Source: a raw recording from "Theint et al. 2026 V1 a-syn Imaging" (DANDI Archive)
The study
Thy1-jRGECO1a mice were injected in primary visual cortex (V1) with either alpha-synuclein pre-formed fibrils, which seed aggregates in neurons, or a control solution. They were imaged awake through a cranial window over the following months, as a model relevant to Lewy body dementias.

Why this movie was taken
It is one of many recordings of spontaneous and visually evoked activity, not chosen for what it shows. Mouse 284, awake and head-fixed, faces a black screen 5 months after injection; the file does not say which injection it got. Two-photon imaging in upper layers of V1; depth not given. Left: fluorescence of the red calcium indicator jRGECO1a, brighter when neurons and their processes fire; it does not report aggregates. Right: dF/F in the same field, against each pixel's 30th percentile in this clip, black 0% to white +83%; faint flickering grain is photon noise. Raw rate 10 Hz, 4 frames averaged, so 0.4 s per frame; 150 frames, 0 to 59.6 s, cut from a longer recording (raw frames 1708-2307 of 3000). Pixels 1.1 µm. Frames were rigidly aligned; motion in depth and bleaching are uncorrected. No stimulus times are listed.

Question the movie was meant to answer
Without patterned visual stimulation, which parts of the field change in fluorescence, when, how strongly, and do they change together or separately?

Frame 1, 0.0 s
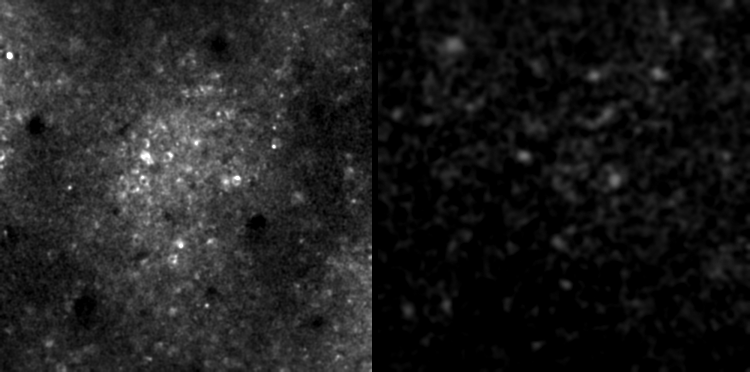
The system is a patch of upper-layer visual cortex in an awake mouse, where excitatory pyramidal neurons sit in neuropil, a dense mesh of dendrites and axons. When a neuron spikes, voltage-gated channels let calcium in; jRGECO1a binds it and brightens. In V1 of Thy1-jRGECO1a mice under anaesthesia the signal then halves in about 0.11 to 0.18 s (PMC6181368), so a bright cell can be nearly dark one 0.4 s frame after its firing stops. Several neurons appear as rings because the indicator carries a nuclear export signal and spares the nucleus. The round dark gaps are probably blood vessels cut across, which carry no indicator. Steadily bright specks may be neurites or indicator trapped in lysosomes, known in these mice; they cannot be read as alpha-synuclein aggregates.

Facing a black screen, V1 still runs on recurrent, thalamic and arousal-related input. The recording asks whether that drive recruits cells singly or pulls cells and neuropil up together.

At the start the network is mostly quiet: the neuropil lies near its baseline, while a few scattered spots, some about the size of a cell body, are modestly raised, below half of the scale. They are separated by silent tissue, which suggests sparse, independent firing rather than a shared event. One frame cannot show whether these signals are rising or decaying.

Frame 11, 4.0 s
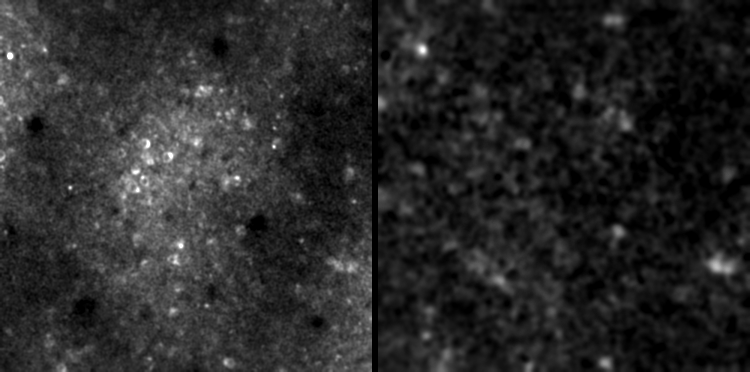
Individual neurons are taking turns firing, over a neuropil signal that swings by several percent. The spots raised at the start largely fade, and different ones replace them: by 0.8 s two neighbours in the upper field and a cell near a vessel are up. A soma at the lower edge then reaches the top of the scale at 1.6 s and stays there through 2.8 s. With an indicator this fast, that plateau needs firing sustained for over a second. It is mostly down at 3.2 s, as expected once spiking stops, and partly up again at 3.6 s. Two adjacent spots near the right edge peak at 2.8 s, dim, and rise again by 4.0 s, so repeated, locally shared drive is possible.

The neuropil is about 6% up at 2.0 s, drops at 2.4 s, reaches 8% at 2.8 s, returns to baseline at 3.2 to 3.6 s and is back near 8% at 4.0 s. This fits weak shared input arriving in pulses, although fine structures also blur slightly at 3.2 s, so some brain movement may add to that dip. Because a pair in the upper right brightens during the dip, the cells are not simply following the background.

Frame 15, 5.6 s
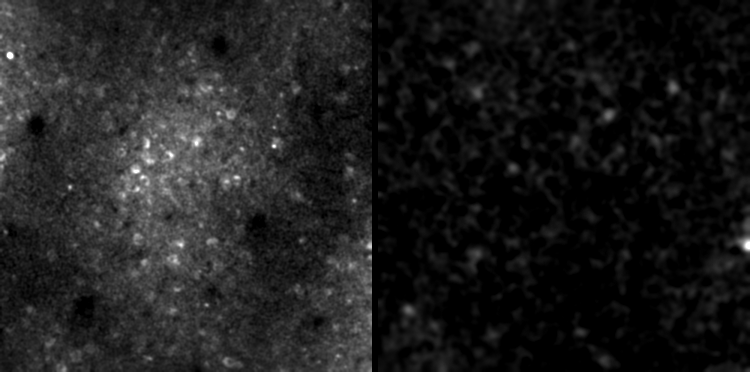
The network is drifting toward a quieter state, while a few neurons keep firing on their own schedules. The neuropil is 7 to 8% up until 4.4 s, halves by 4.8 s and reaches baseline by 5.6 s. The indicator can follow firing within a fraction of a second, so this slower decline probably traces shared input that wanes. Small steady specks keep their contrast over the last step, so a shift in depth is not needed to explain it.

Against this decline, the soma at the lower edge, the site that fired from 1.6 to 2.8 s, brightens strongly at 4.4 s, dims, rises again at 5.2 s and is nearly gone by 5.6 s, as expected if it fires separate bursts. The adjacent right-hand pair stays up together through 4.4 s and fades by 5.2 s, supporting shared local drive or parts of one cell. A source at the right edge switches on at 4.8 s and stays strong at 5.6 s, suggesting sustained firing independent of the neuropil.

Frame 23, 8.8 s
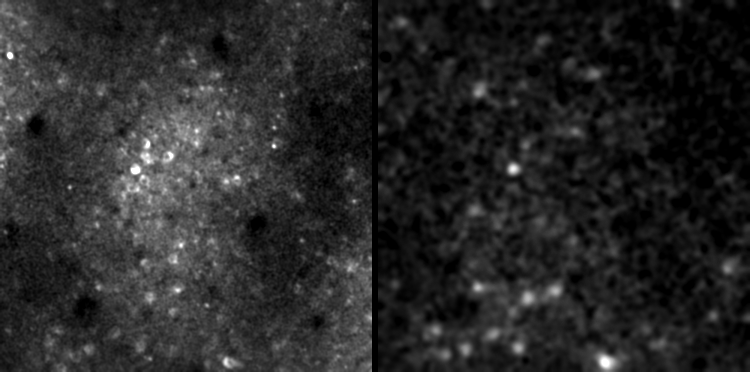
Activity shifts from scattered single cells toward a group in the lower field. The right-edge source stays strong at 6.0 s and has dropped by more than half at 6.4 s, with a remnant at 6.8 s. The lower-edge soma also fires strongly at 6.0 s and is silent by 6.8 s, when two upper-right spots are up and the lower field is nearly quiet. Several lower somata then rise modestly at 7.2 s. At 7.6 s a central soma reaches the top of the scale with a partly different lower set, the lower-edge soma joins at 8.0 s, and most have faded by 8.4 s.

At 8.8 s the central soma returns, and roughly ten lower spots brighten with the lower-edge soma above neuropil raised by about 7%, while the upper right stays darker. Shared local input could recruit such a group without engaging the whole field. The central soma falls from the top at 7.6 s through two-thirds of that level at 8.0 s to baseline at 8.4 s, easily slow enough for calcium clearance. It shows only a steady crescent at rest and fills into a disc when active, while its ringed neighbours keep their outlines. Repeated bursts therefore explain its return better than refocusing.

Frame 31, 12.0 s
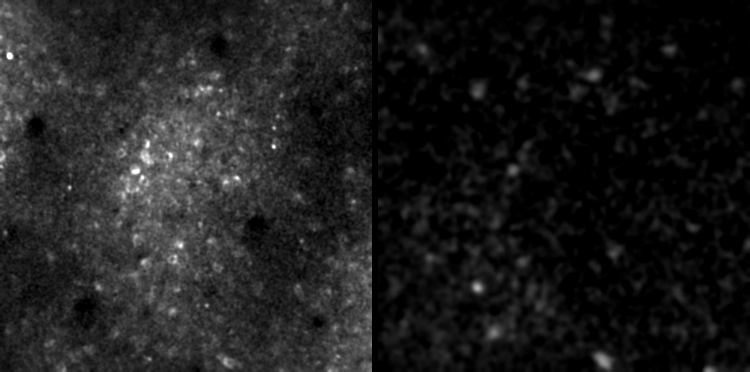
Active sites keep changing as several neurons fire in brief, separate bursts. The lower group seen at 8.8 s is mostly gone by 9.2 s, though one member and the lower-edge soma stay raised, as expected if a short shared drive ends and a few cells fire on. The central soma is strong at 8.8 to 9.2 s, drops out at 9.6 s, is strong again at 10.0 s, silent at 10.4 s, partly up at 10.8 s and strong at 11.6 s. Losses this fast suit jRGECO1a in these mice, so bursts separated by pauses are the simplest reading. The lower-edge soma peaks at 10.4 s, when the central one is silent, but both were strong at 8.8 s, so the two follow separate schedules.

The neuropil rises by about 7% at 10.0 s, when many weak spots join in, and falls to 2% by 10.4 s, a brief shared pulse; fine structures soften a little in that step, so movement may contribute. The adjacent right-edge pair of 2.8 and 4.4 s brightens together at 10.0 s, but only one persists at 10.4 s, which favours two cells over parts of one. A lower-left spot peaks at 11.6 s, then dims. By 12.0 s most tissue is near baseline.

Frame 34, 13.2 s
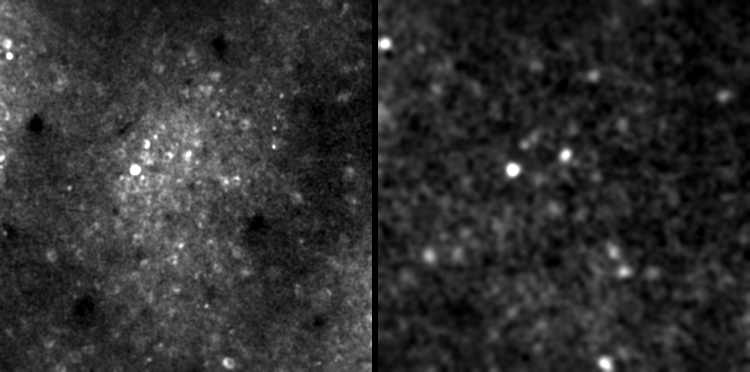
Several separated neurons become strongly bright as a field-wide rise in the neuropil gathers. By 12.4 s modest spots are spread across the lower-left tissue, a source at the upper-left edge is already up and the neuropil is about 7% above baseline. Most of the lower-left spots are gone by 12.8 s, when the central soma goes from weak to the top of the scale and the upper-left source joins it there. Both hold through 13.2 s, when a neighbour of the central soma and two sources below a vessel are also strong. This staggered onset fits separate bursts that overlap in time.

The neuropil reaches 11% at 13.2 s, among the larger shared signals so far, so common input probably raises the chance that each of these cells fires. The central soma fills to a saturated disc around its steady crescent; the dark slit nearby is also present in the first frame, so the disc reports strong calcium rather than a new plane. The lower-edge soma now stays bright alongside the central one, so the two can be active together.

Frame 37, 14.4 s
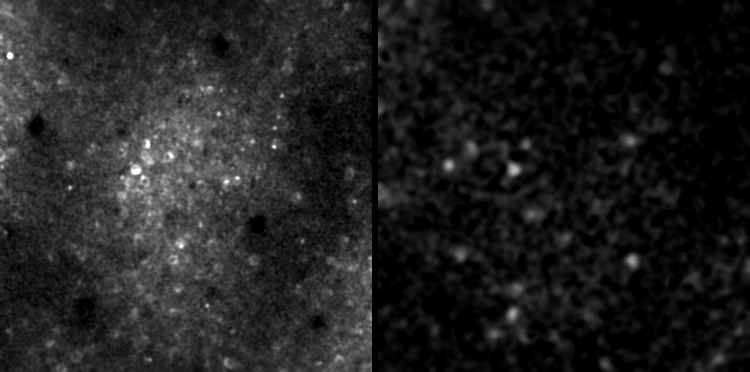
The shared rise in the neuropil peaks and collapses within about a second, leaving a few cells active in quiet tissue. At 13.6 s the neuropil stands about 14% above baseline across most of the field and many more cell-sized spots join in, as expected if common input briefly drives many axons and dendrites. By 14.0 s the upper right is back near baseline while the lower field is still about 10% up, with a cluster of moderately bright spots; by 14.4 s most of that has faded too. This uneven decline fits input that ends at different times in different parts of the patch.

Two lower-left spots hold through 14.0 s before fading, a plausible calcium decay. The upper-left source halves at 13.6 s and is gone by 14.0 s, the same course. The neighbour of the central soma that was strong at 13.2 s drops, and a second central soma between the two fires for a single frame at 13.6 s as a bright ring. The central soma itself drops by about half at 14.0 s but stays partly bright. A spot to its left, clear from 14.0 s, persists as the background falls, favouring separate firing.

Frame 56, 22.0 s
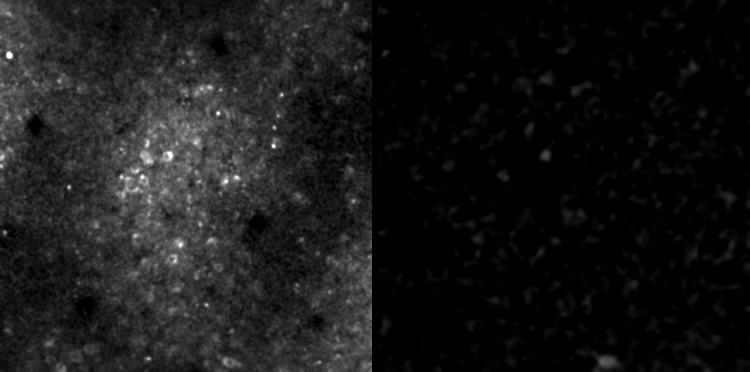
The network returns to sparse firing, with different neurons active while the neuropil mostly lies at or below baseline. The central soma fires again at 14.8 s. By 15.6 s a new set is up: an upper-left source, the central soma's neighbour and several lower-left spots. One lower-left spot is strong from 15.2 to 16.0 s, again at 17.6 s and again at 19.2 s, so it fires repeatedly. A left-edge spot peaks at 17.2 s, when an upper-field neuron is also active, then declines unevenly and is gone by 20.4 s; with so fast an indicator, that long tail implies continued firing.

The neuropil lifts by about 5% at 20.4 s, when the lower-edge soma and a pair in the central group are up. At 20.8 s two well-separated left somata and the lower-edge soma are near the top of the scale while the neuropil has already sunk. The left pair are clear rings, so firing cells are likely; shared input or coincidence could explain their timing.

They fade stepwise at 21.2 s, and by 22.0 s the left pair is silent and the lower-edge soma only weakly raised. The strong lower-edge source at 18.4 s is a neighbour, active while the usual lower-edge soma is silent, so adjacent cells can fire apart.

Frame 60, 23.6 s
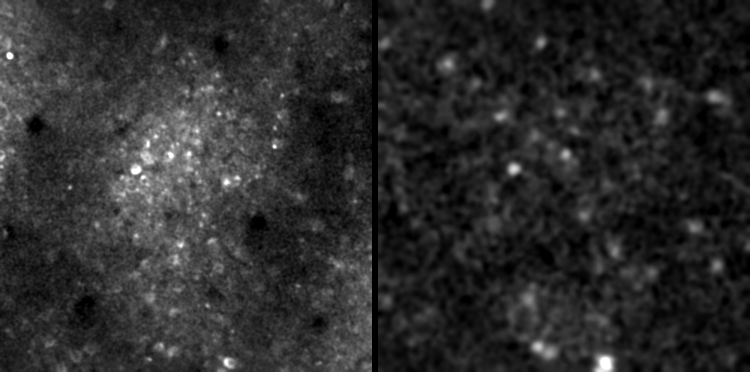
The network moves from near silence into a broadly shared rise, with a few neurons firing strongly before and at its height. At 22.4 s a second central soma, beside the one that filled at 13.2 s, and a cell in the upper field brighten sharply. This second soma stays ringed and its neighbours keep their outlines, so firing is likelier than refocusing. Both dim by 22.8 s and are weak or gone by 23.2 s, a stepwise fall that fits calcium clearance after a short burst.

The neuropil climbs in stages: raised only toward the upper right at 22.8 s, about 5% at 23.2 s, and 9 to 10% in every quarter of the field by 23.6 s, when scattered cell-sized spots join it. This spreading ramp favours shared, perhaps arousal-related, input engaging many neurites.

At 23.6 s the lower-edge soma reaches the top of the scale and the central soma of 13.2 s fills to a strong disc again. Small steady specks change little in this step, so these jumps are most simply firing that rides on the shared rise.

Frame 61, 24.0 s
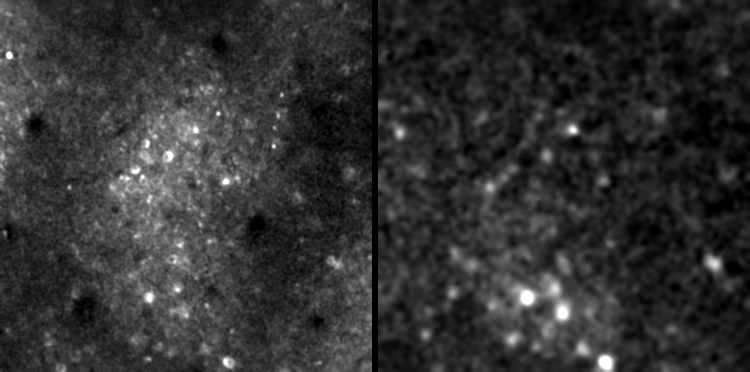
The shared rise reaches its height and concentrates in a local patch of the lower field. Two neighbouring neurons there reach the top of the scale, several cells around them rise and the neuropil between them climbs to about 19% above baseline, while the upper tissue holds at 9 to 10%. More cell-sized sites are active together than in any earlier frame. Shared local input added to a field-wide drive, with calcium entering both somata and neurites, could produce this. One of the two strong cells was already moderately raised in place at 23.6 s, which favours firing that builds up. The lower-edge soma stays saturated beside the patch and a right-hand cell also strengthens in place.

Recruitment is not uniform: the central soma drops to about half within 0.4 s, as expected if its burst has ended, and many upper-field spots fade. Small steady specks keep their contrast through this step, so the plane has probably not moved enough to bring whole somata in or out of view.

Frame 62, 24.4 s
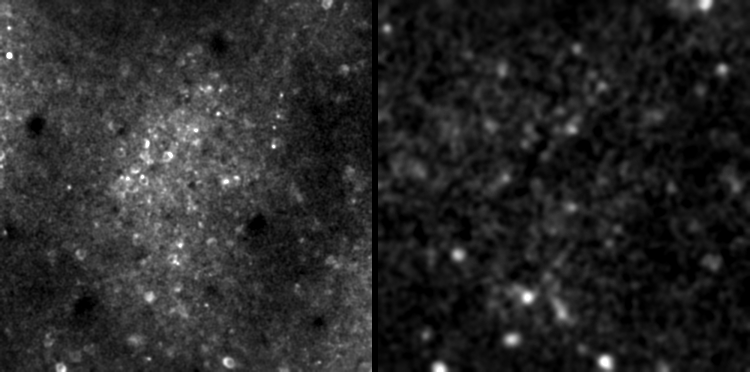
The lower-field patch breaks up as its neuropil falls from about 19% to 8%, level with the rest of the field, and most of the modestly raised cells fade. Of the two strong neighbours, one stays strong as a compact core, consistent with continued firing or a large calcium load clearing. The other dims but keeps the irregular, elongated outline it had at 24.0 s, perhaps a soma and dendrite lying slightly out of focus. Signal persisting at both sites supports real firing at 24.0 s. The right-hand cell also dims, while the lower-edge soma stays strong and ringed, as sustained firing would allow.

Meanwhile, widely separated cells brighten: one at the left, one at the lower-left edge and two at the upper right, and a cell near the lower border stays strong. Fine structures sharpen by about a sixth in this step, so a brain movement has probably just eased and the rings look crisper. That change is far smaller than the 50 to 75% signals of these cells, though those on the image border are less certain. The field as a whole remains weakly raised, so some shared input persists while the cells follow separate courses.

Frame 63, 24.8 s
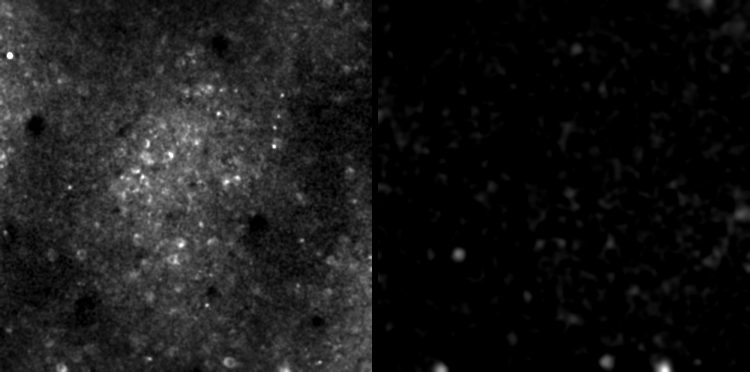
The local network falls almost silent: neuropil drops from about 7% to slightly below baseline across most of the field, leaving a few separate neurons raised. The left soma keeps its ring but loses about half of its signal, and the lower-edge soma drops by about two-thirds in place; both fit calcium being cleared after firing. The cell at the lower-left edge falls by nearly half, while another farther right along that border becomes bright. This mixture suggests cells on separate schedules, even though most end together.

The bright core in the lower patch falls from near the top of the scale to a trace in 0.4 s, and its elongated neighbour disappears. In this mouse line the signal can halve two or three times in that interval, so both losses fit firing that stops with the shared drive. Small steady specks barely change here, so the collapse does not need a depth shift, and the case for real firing in the patch stands.

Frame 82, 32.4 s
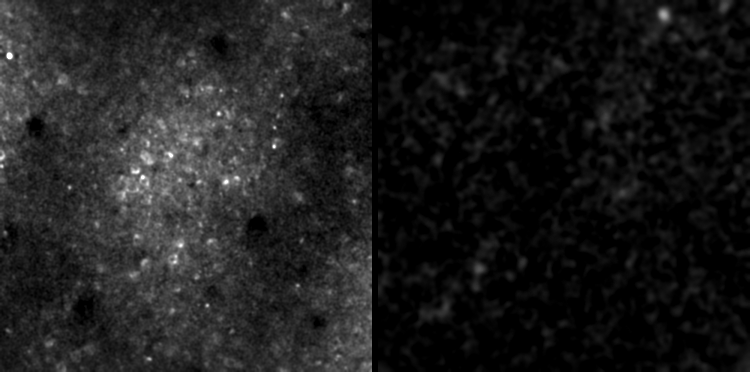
The network stays in sparse firing, with different neurons taking turns over a weak neuropil signal. At 26.0 s a cell near the lower-right vessel and a neighbour of the lower-edge soma reach or approach the top of the scale; both dim at 26.4 s and have faded by 27.2 s, stepwise courses that fit calcium clearance. The second, ringed central soma fires twice: a burst at 26.8 s that halves by 27.2 s, then a climb through 28.0 s to a peak at 28.4 to 28.8 s and silence by 29.2 s. It is recognisable in place throughout. Of two right-hand neurons, one rises at 29.6 s, both are up at 30.0 s and both are gone by 30.4 s, so shared local input or coincidence could explain their overlap.

The neuropil makes one small field-wide swell of about 6% at 26.8 s and otherwise hovers near baseline, dipping about 5% below it at 29.2 to 29.6 s and again near 31.2 s. There is little sign of strong common drive. By 32.4 s the neuropil is back at baseline and one upper-right site, also raised at 26.0 s, brightens again, perhaps the same cell firing anew.

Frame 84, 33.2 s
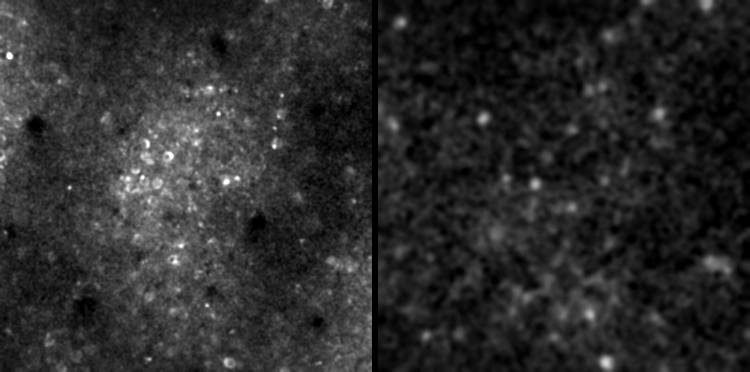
The network moves from near silence into a widespread but modest rise, in which scattered neurons brighten one after another above a lifting neuropil. The neuropil is about 5% up in every quarter of the field by 32.8 s and 9% by 33.2 s, slightly more in the lower field, as expected if shared input drives many neurites. The lower-edge soma, a lower-field spot, a small central spot and a right-hand site start modestly at 32.8 s and strengthen in place, the last becoming an adjacent pair. This stepwise build-up fits firing that increases with the shared drive. A left-hand cell becomes strong only at 33.2 s, so recruitment looks staggered.

The upper-right site of 32.4 s has fallen silent by 32.8 s, a drop within reach of calcium clearance in these mice, while a soma lights beside one of the steady specks right of centre. The speck itself stays as it was while the cell body around it brightens, so the two signals are separable.

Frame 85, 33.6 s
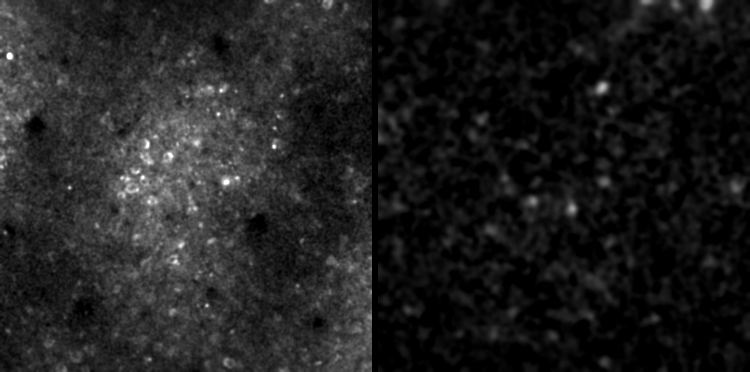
The widespread rise collapses within one 0.4 s step, leaving a few separate neurons above neuropil that is only about 2% above baseline. The lower-edge soma falls from strong to a trace, the lower-field spot and right-hand pair nearly vanish, and the left-hand cell becomes barely detectable. Shared input that ends abruptly would give this pattern, because jRGECO1a in these mice can lose most of its signal in 0.4 s. Small steady specks lose only a few percent of their contrast in the step. Brain movement may have added a little, but it probably did not remove these cells.

Not everything falls. A spot right of centre holds in place, and an upper-field site brightens from modest to strong, which suits continued or new firing. Somata at the upper-right border also strengthen, but a residual sideways shift could exaggerate signals there. The small central spot falls silent and a different cell just below it rises, so even here neurons exchange roles as the shared drive ends.

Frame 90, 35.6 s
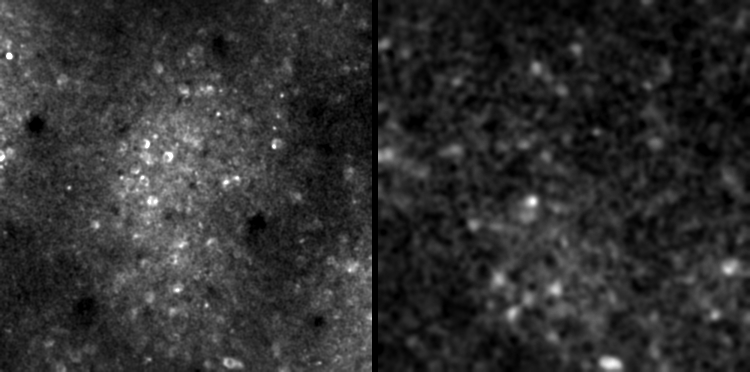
The network falls almost silent at 34.0 s, then two field-wide rises follow in under two seconds. The spots of 33.6 s are gone within one step, a loss that calcium clearance allows once firing stops.

At 34.4 s the neuropil jumps by about 8% across the field and some twenty cell-sized sites light, including the adjacent right-hand pair, an upper-field cell and the small central spot. This first rise halves by 34.8 s, fitting a brief shared drive. At the lower-right border the activity outlasts it: a source there reaches the top of the scale at 34.8 s while the surrounding neuropil falls, then dims but persists through 35.6 s, so local firing is likely. A left-edge source also fades slowly in place from 34.8 s.

An upper-field neuron jumps from modest to strong at 35.2 s and drops by more than half by 35.6 s, as a short burst would. By then a second rise is under way: the neuropil reaches about 15% in the lower field and 8 to 10% in the upper, and the lower-edge soma, a soma in the central group and several lower cells are bright. Shared input that is strongest in the lower field explains this best.

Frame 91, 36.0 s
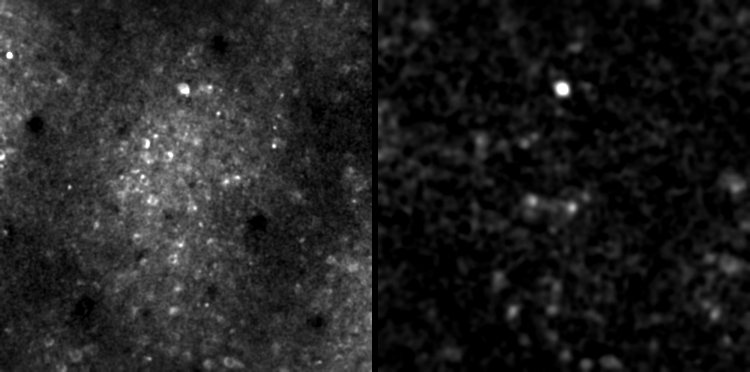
The second field-wide rise ends and one upper-field neuron now dominates. This is the cell that fired at 35.2 s; it dropped at 35.6 s and now goes back to the top of the scale. Two bursts within a second, the second after most other cells have stopped, suggest that it runs on its own schedule. A neighbour in the same row stays in place, which also favours firing.

Elsewhere the neuropil falls from about 12% to 3% and the lower-edge soma drops from near the top of the scale to a trace. Fast clearance after a shared drive ends would produce both, and small steady specks change no more in this step than in most others, so a depth shift is not needed.

Some signals outlast the drop: the central-group soma, a lower-left cell and the lower-right border source dim but persist, as expected if they fire a little longer. A small spot appears right of the central-group soma, faintly linked to it, perhaps by a neurite, though one frame cannot show they belong to the same cell.

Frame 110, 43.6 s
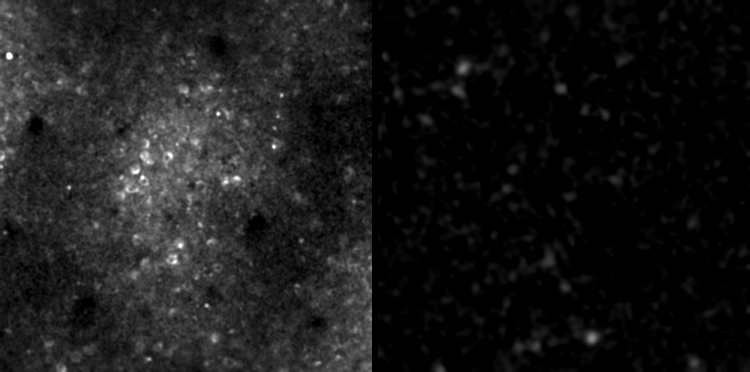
The network winds down from isolated strong firing to a mostly quiet state, broken by brief swells in the neuropil. The upper-field neuron of 36.0 s declines step by step at 36.4 and 36.8 s and is silent by 37.2 s, a course slower than the indicator's own decay, so its firing probably tapers. A lower-field soma is near the top of the scale from 36.8 to 37.2 s.

At 37.6 s the neuropil rises by about 8% and some twenty sites light, led by a soma in the lower field, while the first lower soma is already dimming; one step later almost all of it is gone. A weaker rise at 38.4 s, mainly on the left and in the lower field, sinks below baseline by 40.0 s, and a smaller one at 41.2 s favours the upper and left tissue and ebbs by 43.6 s. These fit fluctuating shared input.

Between the swells single cells still fire: a lower-field cell at 39.2 to 39.6 s, the second central soma at 40.8 s and the central soma at 42.0 s. At 43.6 s a soma near the lower edge and an upper-left pair are modestly raised, and the upper-field neuron's site is faintly up again, suggesting weak new firing.

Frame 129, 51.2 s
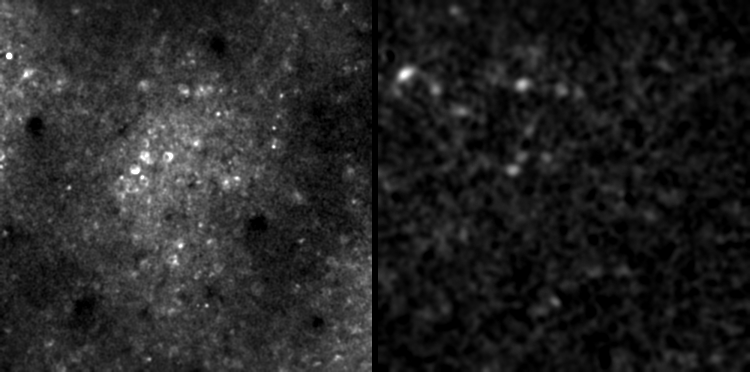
The network stays in sparse firing, with separate neurons taking turns over weak neuropil swings, and activity gathers in the upper left by the end. One of the upper-left pair strengthens at 44.8 s while its partner fades. It is nearly gone by 46.0 s, then brightens again at the same site at 48.0 s and most strongly at 48.8 s, so separate bursts are plausible.

The central soma fires for longer than any other cell here: it reaches the top of the scale at 47.6 s, stays high through 48.8 s, halves by 49.2 s and is moderately raised again at 50.8 to 51.2 s. An indicator that clears in a fraction of a second would not hold this level without continued spiking. The soma again fills to a disc around its steady crescent, while neighbouring rings look the same before and during the event.

A cell near the upper-left edge is modest from 50.0 s and jumps to near the top of the scale at 51.2 s, as expected if its firing increases. The upper-field neuron peaks at 50.4 s and weakens by then, as another cell brightens.

The neuropil rises by 4 to 6% at 44.8 to 45.6 s, sinks below baseline at 46.4 s and is about 5% up at 51.2 s. At 47.6 s the central soma peaks over neuropil at baseline, so broad common drive is not required for strong firing.

